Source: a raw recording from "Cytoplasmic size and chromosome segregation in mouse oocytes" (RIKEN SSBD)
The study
The authors make the cytoplasm of mouse oocytes artificially smaller or larger, film controls alongside, and test whether cytoplasmic size affects the acentrosomal spindle, the chromosomes and the entry into anaphase in meiosis I.

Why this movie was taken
It is one of many raw recordings collected to compare oocytes of different cytoplasmic size. Whether this oocyte is halved, doubled or a control was not recorded, and it was not chosen for what it shows. Left panel: confocal fluorescence, a maximum projection of 11 planes 4 µm apart; green (EGFP) is probably spindle microtubules and magenta (mCherry) probably chromosomes, both inferred because the archive names no markers. Right panel: transmitted light, middle plane only. The field is 53 µm wide (0.119 µm per pixel). There are 198 frames, about 5.02 min apart, from 0 to 989.9 min; the stage at the first frame is not recorded. Jumps of the whole field are probably re-centring by the microscope. Contrast is fixed per channel, images are smoothed, and bleaching is uncorrected. 26 frames are missing and black.

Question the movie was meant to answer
How do the spindle and chromosomes behave over time in an oocyte of a given cytoplasmic size?

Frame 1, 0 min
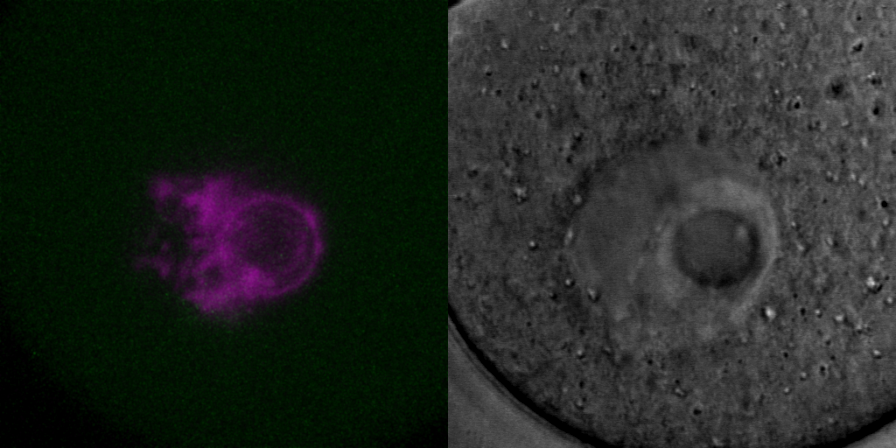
This is a fully grown mouse oocyte, which normally waits in prophase I with its paired homologous chromosomes inside a large nucleus, the germinal vesicle. When Cdk1-cyclin B becomes active, the nuclear envelope breaks down and the chromosomes condense. Microtubules then assemble a spindle without centrosomes, using many acentriolar organizing centres and chromatin signals. Once kinetochores attach, the checkpoint relaxes, APC/C triggers anaphase, and one set of homologues leaves in a small polar body. The experiment asks whether cytoplasmic volume alters spindle form, chromosome alignment and the stringency of anaphase entry, perhaps by diluting or supplying factors made at the nucleus or kinetochores.

Here the oocyte still appears to be in prophase. A granule-free germinal vesicle about 25 µm wide holds one round nucleolus of about 10 µm, and organelles remain outside its boundary, so the envelope probably still excludes them. The presumed chromatin marker rims the nucleolus and spreads from it as clumps and strands, resembling the surrounded-nucleolus state that in other work marks meiotically competent oocytes. The presumed microtubule marker is faint and diffuse, with no spindle. The cell extends beyond the field, but its curved cortex fits a sphere roughly 70 µm across, near the usual 70–80 µm of mouse oocytes [PMC4728387]. Halving such a cell would leave about 56 µm and doubling it about 88 µm, so its volume is probably close to normal, whatever its treatment.

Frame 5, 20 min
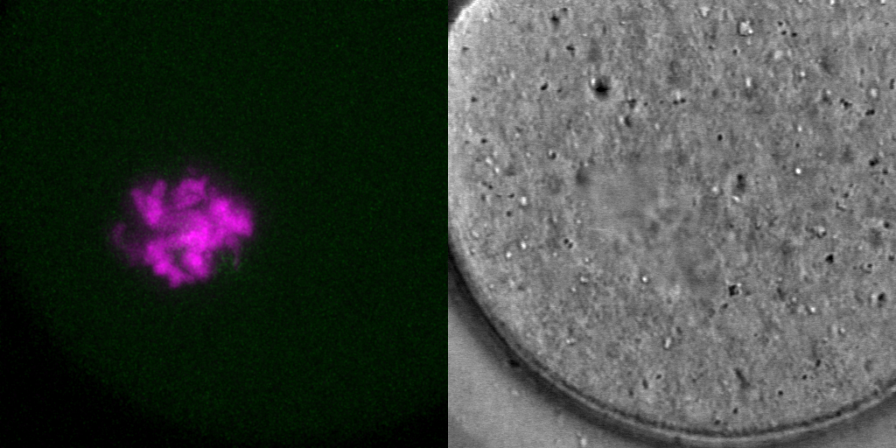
The oocyte has left prophase arrest. Its germinal vesicle breaks down between 5 and 10 min: the envelope and nucleolus are still sharply outlined at 5 min, but by 10 min the nucleolus has gone and only a ragged, granule-poor patch marks the former nucleus. That patch has shrunk by 20 min, so cytoplasm and organelles are probably mixing into the nucleoplasm. Rising Cdk1-cyclin B activity probably drives this by phosphorylating lamins, nuclear pore proteins and nucleolar components. The chromatin ring contracting as the nucleolus vanishes argues against a mere focus shift.

The chromatin condenses at the same time, from a shrunken ring with trailing strands at 10 min to a cluster of thick clumps about 14 µm across at 20 min. Its brightening fits the same marker packed into less volume, perhaps with condensin's help. The presumed microtubule marker shows at most a faint wisp beside the chromosomes, so spindle assembly has barely begun, if at all.

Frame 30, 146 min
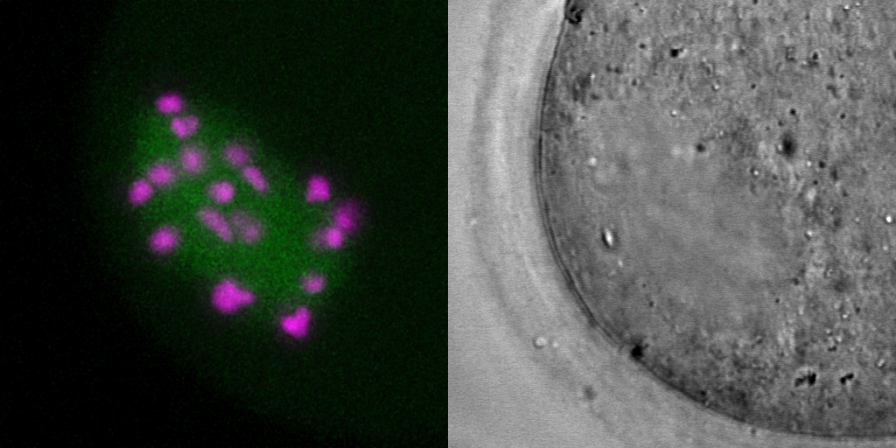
The oocyte is building its acentrosomal spindle from the chromosomes outward, and is now in prometaphase. The presumed microtubule marker, a haze around the chromosomes at 40 min, forms a compact round mass about 16 µm across by 60–70 min, with bivalents ringing it. From about 111 min the mass elongates, reaching nearly 30 µm by 146 min. Its peak brightness falls slightly while its total signal keeps rising, as expected if new microtubules spread over a growing array. Chromatin-driven nucleation, probably through Ran-GTP, and acentriolar organizing centres would supply the microtubules. Kinesin-5 sliding may drive the elongation, though no focused poles are visible.

The clumps resolve into compact bodies, presumably bivalents, by 60 min. They spread from about 16 µm across then to nearly 30 µm by 146 min, many lying around the microtubule mass. In other mouse oocytes, early bivalents are similarly pushed to the spindle surface before congression. Here no metaphase plate exists, and stable kinetochore attachments cannot be judged.

The granule-poor zone enlarges around the chromosomes as well, so the growing spindle probably excludes organelles; it is no longer simply the germinal vesicle's remnant.

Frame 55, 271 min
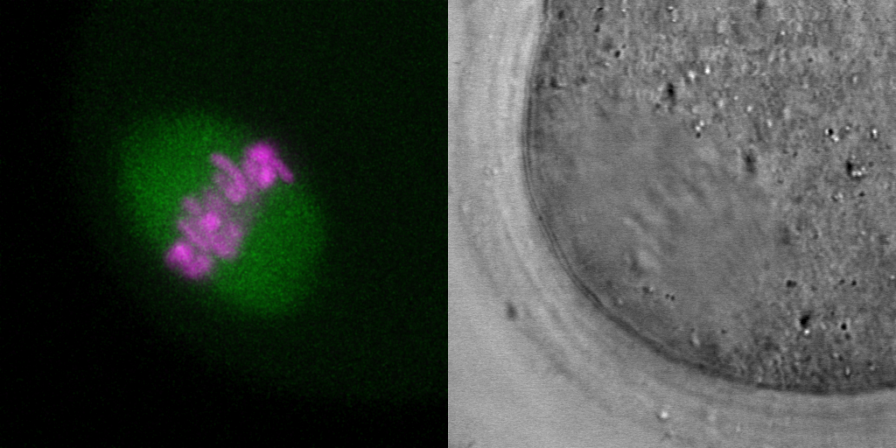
The oocyte has turned its scattered bivalents into a nearly aligned metaphase I plate on a bipolar spindle. At 186 min some bivalents still lie at the spindle's flanks and toward its ends. By 211 min the spindle is a clear barrel and several bivalents lie stretched along its axis, which suggests that their homologues are being pulled toward opposite poles while chiasmata hold them together. A cluster at the spindle's flank joins by 231 min, single outliers remain at 241–251 min, and by 271 min the chromosomes form a band about 19 µm across, with a few still uneven.

CENP-E and chromokinesins probably aid congression as end-on kinetochore attachments mature, though attachments cannot be seen here. As the bivalents align, the spindle shortens from about 34 to 28 µm at nearly constant width, and the presumed microtubule marker brightens slightly while its total changes little. The array is therefore probably compacting rather than growing, although a tilt could shorten it in projection. Its blunt ends fit poles organized without centrosomes, probably by NuMA and dynein.

The spindle lies roughly parallel to the nearby cortex, so no pole clearly faces it yet. No homologues have separated: alignment precedes anaphase, but does not show that the checkpoint is satisfied.

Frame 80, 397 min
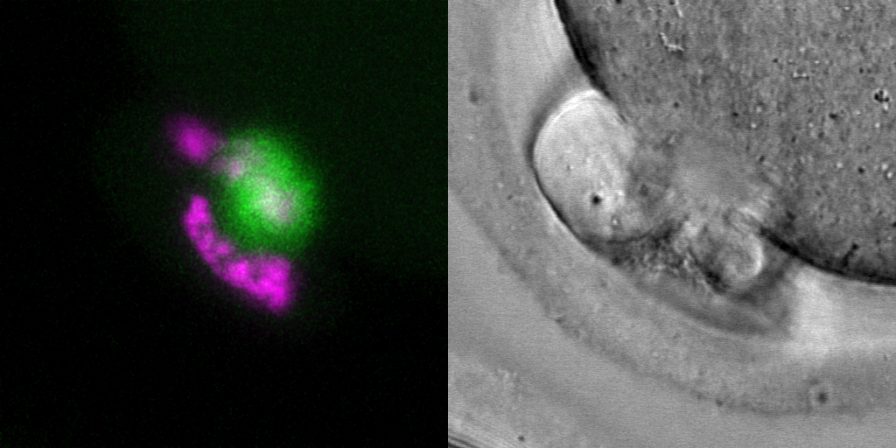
The oocyte has entered anaphase I and is dividing its cytoplasm. Bivalents stay near the equator, stretched under tension, through 312 min. From 332 min the chromosome field broadens into roughly 20 separate bivalents while the spindle shortens in projection by about a fifth and widens, and by 357 min the bivalents stretch toward the cortex rather than along it. This fits a spindle that turns or tilts one pole toward the cortex, perhaps driven by cortical actomyosin forces; temporary misalignment could contribute.

The bivalents are still intact at 367 min. By 377 min some 35–45 smaller bodies, near the 40 dyads expected, have replaced them and the cortex buckles, so homologues separate within this ten-minute step. APC/C presumably activates separase to cleave arm cohesin, while centromeric cohesin still holds sister chromatids together.

By 387–397 min two curved chromosome bands lie side by side: one in the protruding, crumpled cortex, probably entering the polar body, and a dimmer one over the microtubules, with its outer end free of them. The microtubule mass has shrunk and become about twice as bright as at 367 min, probably as the central spindle begins to bundle. A clear bleb nearby suggests strong cortical contraction. Projection hides whether segregation is equal, and abscission is not yet evident.

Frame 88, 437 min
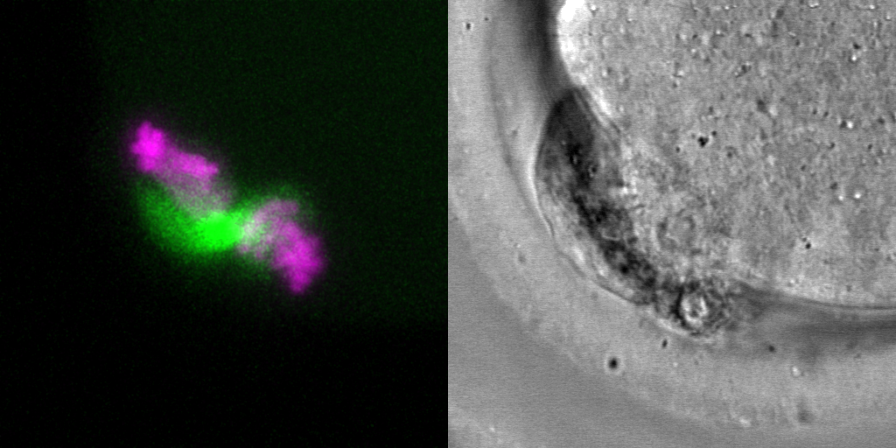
The oocyte is completing anaphase I and extruding its first polar body. The presumed microtubule marker, a broad mass at 402 min, has a bright, narrow waist by 412 min, with arrays fanning out on both sides. The two chromosome bands turn with the spindle, and by 437 min one lies on each side of that waist, so the homologues have probably gone to opposite sides. The contractile ring is probably compressing antiparallel central-spindle microtubules into a midbody, with PRC1 and centralspindlin likely bundling them and guiding RhoA-driven furrowing.

The outer band, which lay in the protruding cortex, is pulled apart on the way: at 412–417 min it forms two clumps about 10 µm apart, joined by a thin trail of small bodies, and one clump overlaps the waist. By 427–437 min the clumps have rejoined into a single set beside the waist. Furrowing or folding of the extruding cytoplasm may have stretched the set; lagging chromosomes would look similar in projection, but the reunion argues against any being trapped in the waist.

The large clear bleb is lost by 417 min, and a granular polar body is left flattened beneath the zona pellucida, so organelles have entered the extruded cytoplasm. Equal segregation cannot be confirmed, and the persistent microtubule link gives no sign of completed abscission.

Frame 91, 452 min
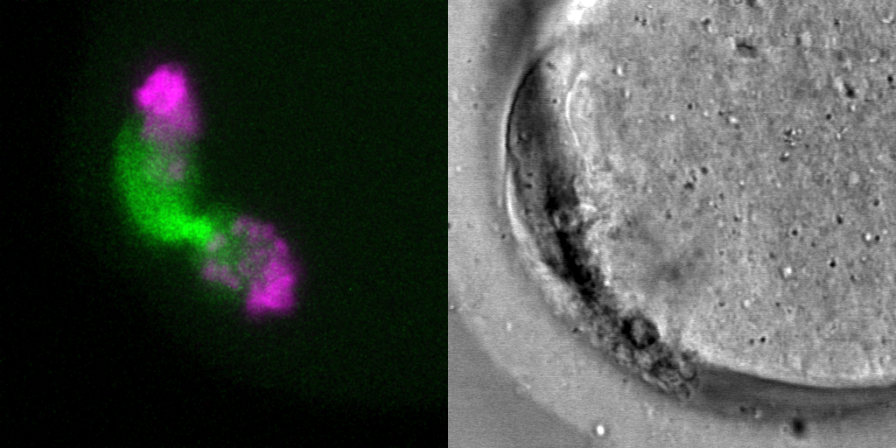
The oocyte is carrying its separated homologues farther apart while the microtubule bridge between them narrows. The centres of the two chromosome sets move from about 15 to 22 µm apart in projection, and the central array stretches into a curved bundle. Antiparallel microtubule sliding could push them apart, as could bending as the polar body spreads under the zona. The bright waist shrinks and dims, consistent with the furrow compacting a midbody and some microtubules being lost, but the bridge persists and abscission is not visible.

The two sides differ. One keeps a dense microtubule array behind a chromosome set that becomes more compact; this is the set that lay in the protruding cortex, so it probably belongs to the polar body. On the other side, the chromosomes open into an arc around a weaker array, perhaps early reorganization toward meiosis II.

From 442 min a dimmer tail with a small body trails the compact set, and other small bodies lie on the waist side of the arc. The tail may be the rear of the set still drawing in after it was stretched, or true laggards; projection cannot tell these apart.

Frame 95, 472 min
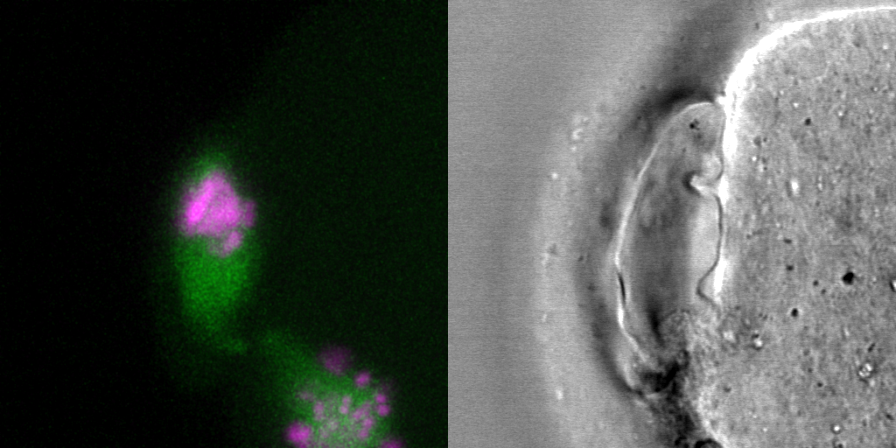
The oocyte is leaving meiosis I: its central spindle is coming apart while its retained chromosomes disperse, probably starting meiosis II assembly. The midzone microtubules pinch to a thin neck with a dark gap by 462 min and fade to a trace by 472 min. That local loss is too fast for bleaching alone and fits midbody compaction and microtubule disassembly after Cdk1 falls, but abscission remains unproven.

The polar body is now a distinct, smooth-edged lens. The compact chromosome set and its microtubule array overlap it, so the polar body probably received that set. The other set, on the oocyte side, loosens into separate bodies, presumably dyads, spread over about 18 µm around a diffuse microtubule mass by 467 min. Returning Cdk1 activity and chromatin-driven nucleation probably support this, without an intervening nucleus; no bipolar spindle is visible yet.

The trailing body has rejoined the compact set, arguing against a chromosome permanently left behind there.

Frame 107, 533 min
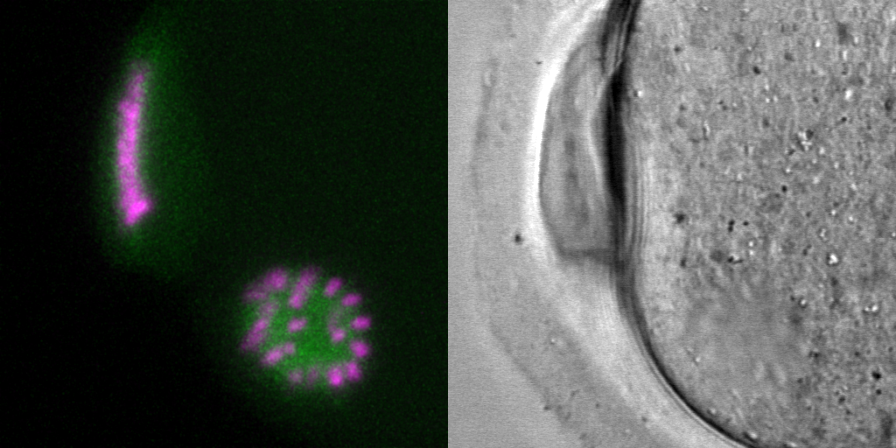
The oocyte is building toward meiosis II, while the polar body keeps a microtubule array of its own around its chromosomes. The retained chromosomes resolve into roughly 20 compact bodies, near the 20 dyads expected in mouse, although projection prevents a reliable count. By 492 min they surround a rounded microtubule mass, and the group reaches about 15 µm across by 533 min. This resembles the prometaphase belt seen in meiosis I, but an early spindle viewed end-on would look similar, and no plate is evident. Its granule-poor zone stays near the cortex, where Arp2/3-driven flow may hold it.

In the polar body, the presumed microtubule marker clears from the side facing the former bridge but stays about as bright around the chromosomes as in the oocyte's spindle. Between 508 and 533 min this array narrows and lengthens to about 22 by 5 µm, and the chromosomes spread along it from a clump into a narrow band about 19 µm long, parallel to the flattened body. Microtubule elongation, or squeezing of the polar body under the zona, could draw them out, though a sheet seen edge-on could contribute. No chromosome plate forms across it.

The link is no longer visible from 492 min, and the basal lobe merges into the polar body, so abscission is likely but not directly resolved.

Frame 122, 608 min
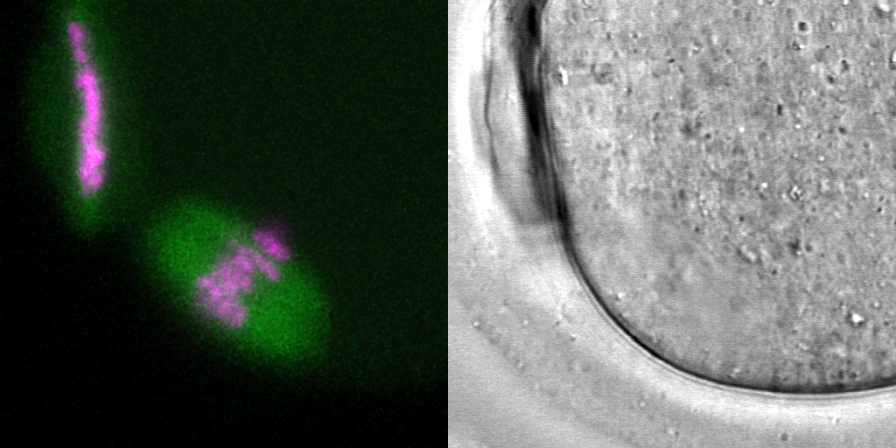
The oocyte has assembled a bipolar meiosis II spindle and gathered most of its retained dyads near the equator. The dyads stay scattered through 543 min; by 558 min the microtubule array has lengthened and extends beyond them on opposite sides, and by 573 min they form an uneven band. Kinetochore pulling and chromokinesins probably drive this congression, but rotation of an early spindle from an end-on view would also turn a belt into a band. The barrel, about 25 µm long, then lies parallel to the nearby cortex, the usual arrangement in metaphase II mouse oocytes. From 573 to 608 min the band stays irregular, with a small group at its cytoplasmic edge and no sister separation. This is compatible with the arrest that Emi2 imposes by inhibiting APC/C, but too brief to prove it.

The polar body forms a clear bleb by 543 min, which gradually flattens, probably through membrane detachment and actin recovery. Its chromosomes remain a narrow band, embedded in a thin, tapering microtubule array that extends a little beyond them at both ends and is about as bright as the oocyte's spindle. They stay strung along the array rather than gathering across its middle.

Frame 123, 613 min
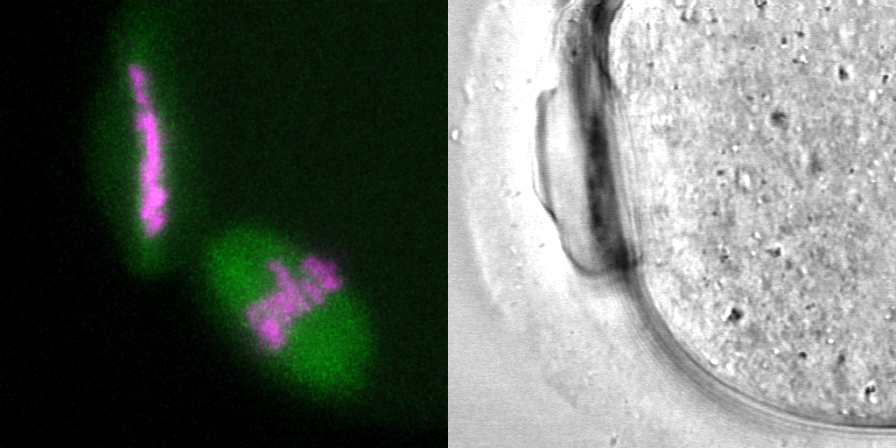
The oocyte holds its bipolar meiosis II spindle without entering anaphase, and little biological change is evident over these five minutes. The barrel of presumed microtubules keeps its length of about 25 µm and its orientation along the cortex. The dyads still form one uneven band across its middle, with no sister separation. The small group at the band's cytoplasmic edge now looks more continuous with the rest. Kinetochore microtubules may be drawing it in, but a slight tilt of the spindle in projection would look the same.

The polar body's chromosomes remain a narrow band of unchanged length, strung along their thin microtubule array and not gathered into a plate.

The polar body's sharper outline and clear outer zone do not demonstrate a new bleb: the field jumped, and granules now fill the formerly granule-poor spindle region, so the transmitted-light plane probably moved to another depth. Continued stability fits metaphase II arrest, but five minutes adds little evidence for it.

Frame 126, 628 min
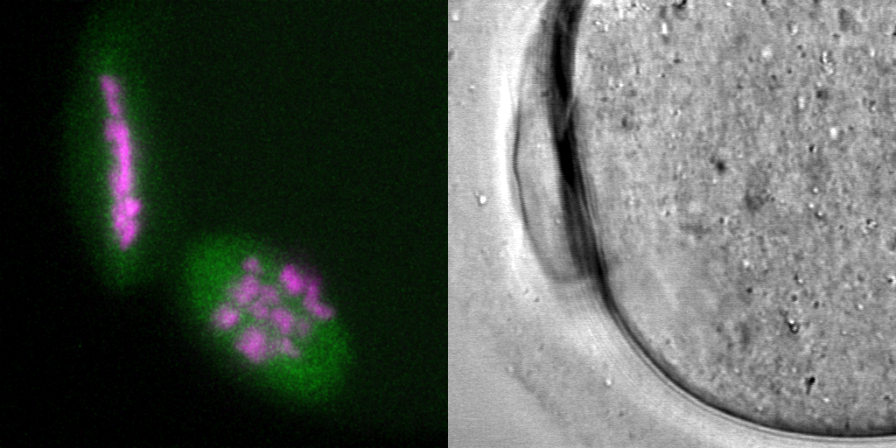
The oocyte's meiosis II plate appears to open, yet sister chromatids have not separated. The uneven band breaks up by 618 min, and by 628 min at least a dozen distinct clumps, presumably dyads or small groups, spread over about 11 µm of the spindle's length, clearly more than the band's earlier 7–8 µm. Two opposing sets would be expected in anaphase II, and none form. A tilt of the spindle by about 25 degrees would expose a disc-shaped plate this much and shorten so broad a barrel by only 1–2 µm; the barrel does shorten, by about 1 µm, and widens slightly. Tilting is therefore at least as likely as dyads sliding along the spindle while attachments are corrected, perhaps through Aurora B/C. Metaphase II arrest remains possible.

The spindle's microtubule signal is slightly dimmer, but a depth shift, also suggested by the granule-poor zone returning beneath the cortex, could explain this. The polar body's chromosomes remain a narrow band along their own microtubule array. Its stepped outer edge becomes smoother, probably as the bleb settles, though focus may contribute.

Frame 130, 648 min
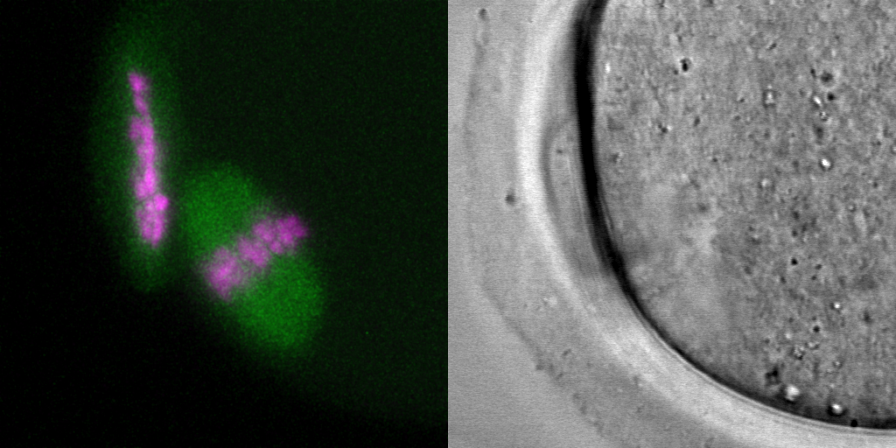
The oocyte's dyads gather again into a metaphase II plate without sister separation. They are spread along the spindle at 628 min, narrow to an uneven band at 643 min and, by 648 min, form a plate about 5 µm thick and 13 µm wide, with clear microtubule-filled half-spindles on both sides. Balanced kinetochore pulling and chromokinesin forces could drive this.

However, the spindle also moves about 8 µm closer to the polar body in projection and changes direction slightly, with its granule-poor zone following. Actin-driven migration along the cortex could do this, as could the oocyte rolling within the zona. Rolling would also bring a tilted plate back to edge-on view. Opening and closing within 35 min, with no lasting disorder, is easier to explain by tilting than by true loosening, and fits metaphase II arrest.

The polar body's chromosomes keep their length but look more beaded, still strung along their microtubule array; the body's altered outline probably reflects focal depth.

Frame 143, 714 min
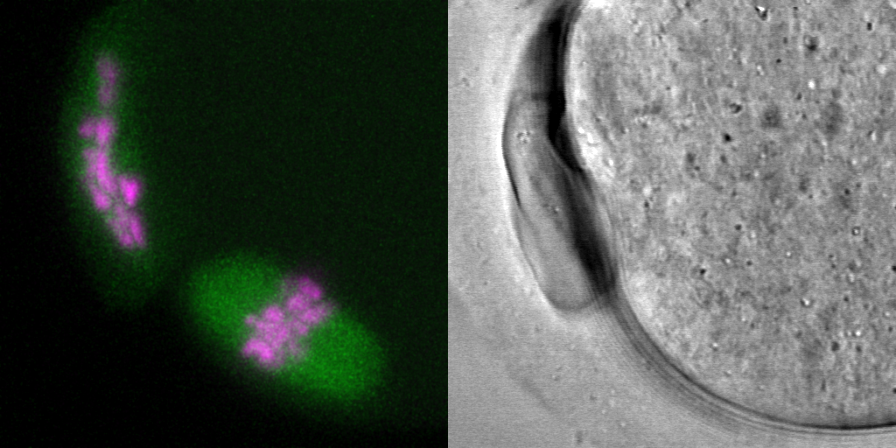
The oocyte keeps its meiosis II spindle without entering anaphase, but the spindle moves away from the polar body and its plate again appears to open and close. The plate broadens by 668 min, spreads at 693 min into dyads around a partly clear centre, and closes to an uneven band about 7 µm thick by 714 min. The spindle's projected length falls by only a few micrometres at the widest opening and then recovers, and no opposing sister sets form. A tilted plate seen partly face-on would look this way; transient loss of alignment remains possible, but this repeated recovery makes it less likely.

Meanwhile, the plate first draws a little closer to the polar body's chromosomes, about 14 µm away at 658 min, and then retreats to about 28 µm by 714 min. The spindle turns with the curving cortex, as actin-driven sliding or rolling of the oocyte could produce.

The polar body's chromosomes separate into a bent, ragged row as the microtubule array around them broadens from about 6 to 8 µm. The array stays about as bright as the oocyte's spindle, but still carries no plate. The oocyte surface beneath it indents from 693 min, perhaps as the polar body rounds up and presses inward, though changing depth or rolling could contribute.

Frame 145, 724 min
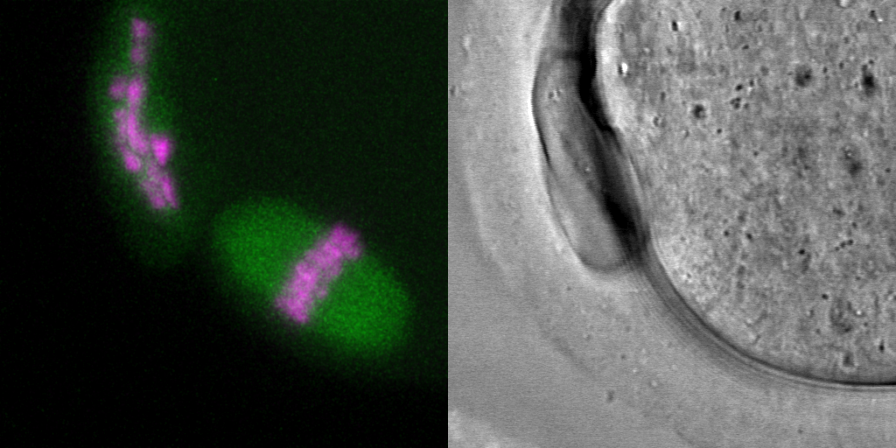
The oocyte closes its meiosis II plate into one of the tightest forms seen so far, and the straightest, with no sister separation. The dyads, an uneven band about 7 µm thick at 714 min, now form a continuous bar about 4 µm thick and 12 µm wide, squarely across the spindle with chromosome-free half-spindles on both sides. Balanced kinetochore pulling and chromokinesin forces probably hold them there, while Emi2 may be restraining APC/C. The barrel keeps its length of roughly 26–27 µm and its orientation along the cortex.

Final congression could tighten the plate, but a tilt of only 10–15 degrees toward an edge-on view would suffice. The polar body's chromosome row keeps almost exactly the same shape, so a large roll of the whole oocyte is unlikely; any tilt was small or confined to the spindle. The spindle's retreat from the polar body has also paused: their chromosomes remain about 27–28 µm apart, and both shift together with the field.

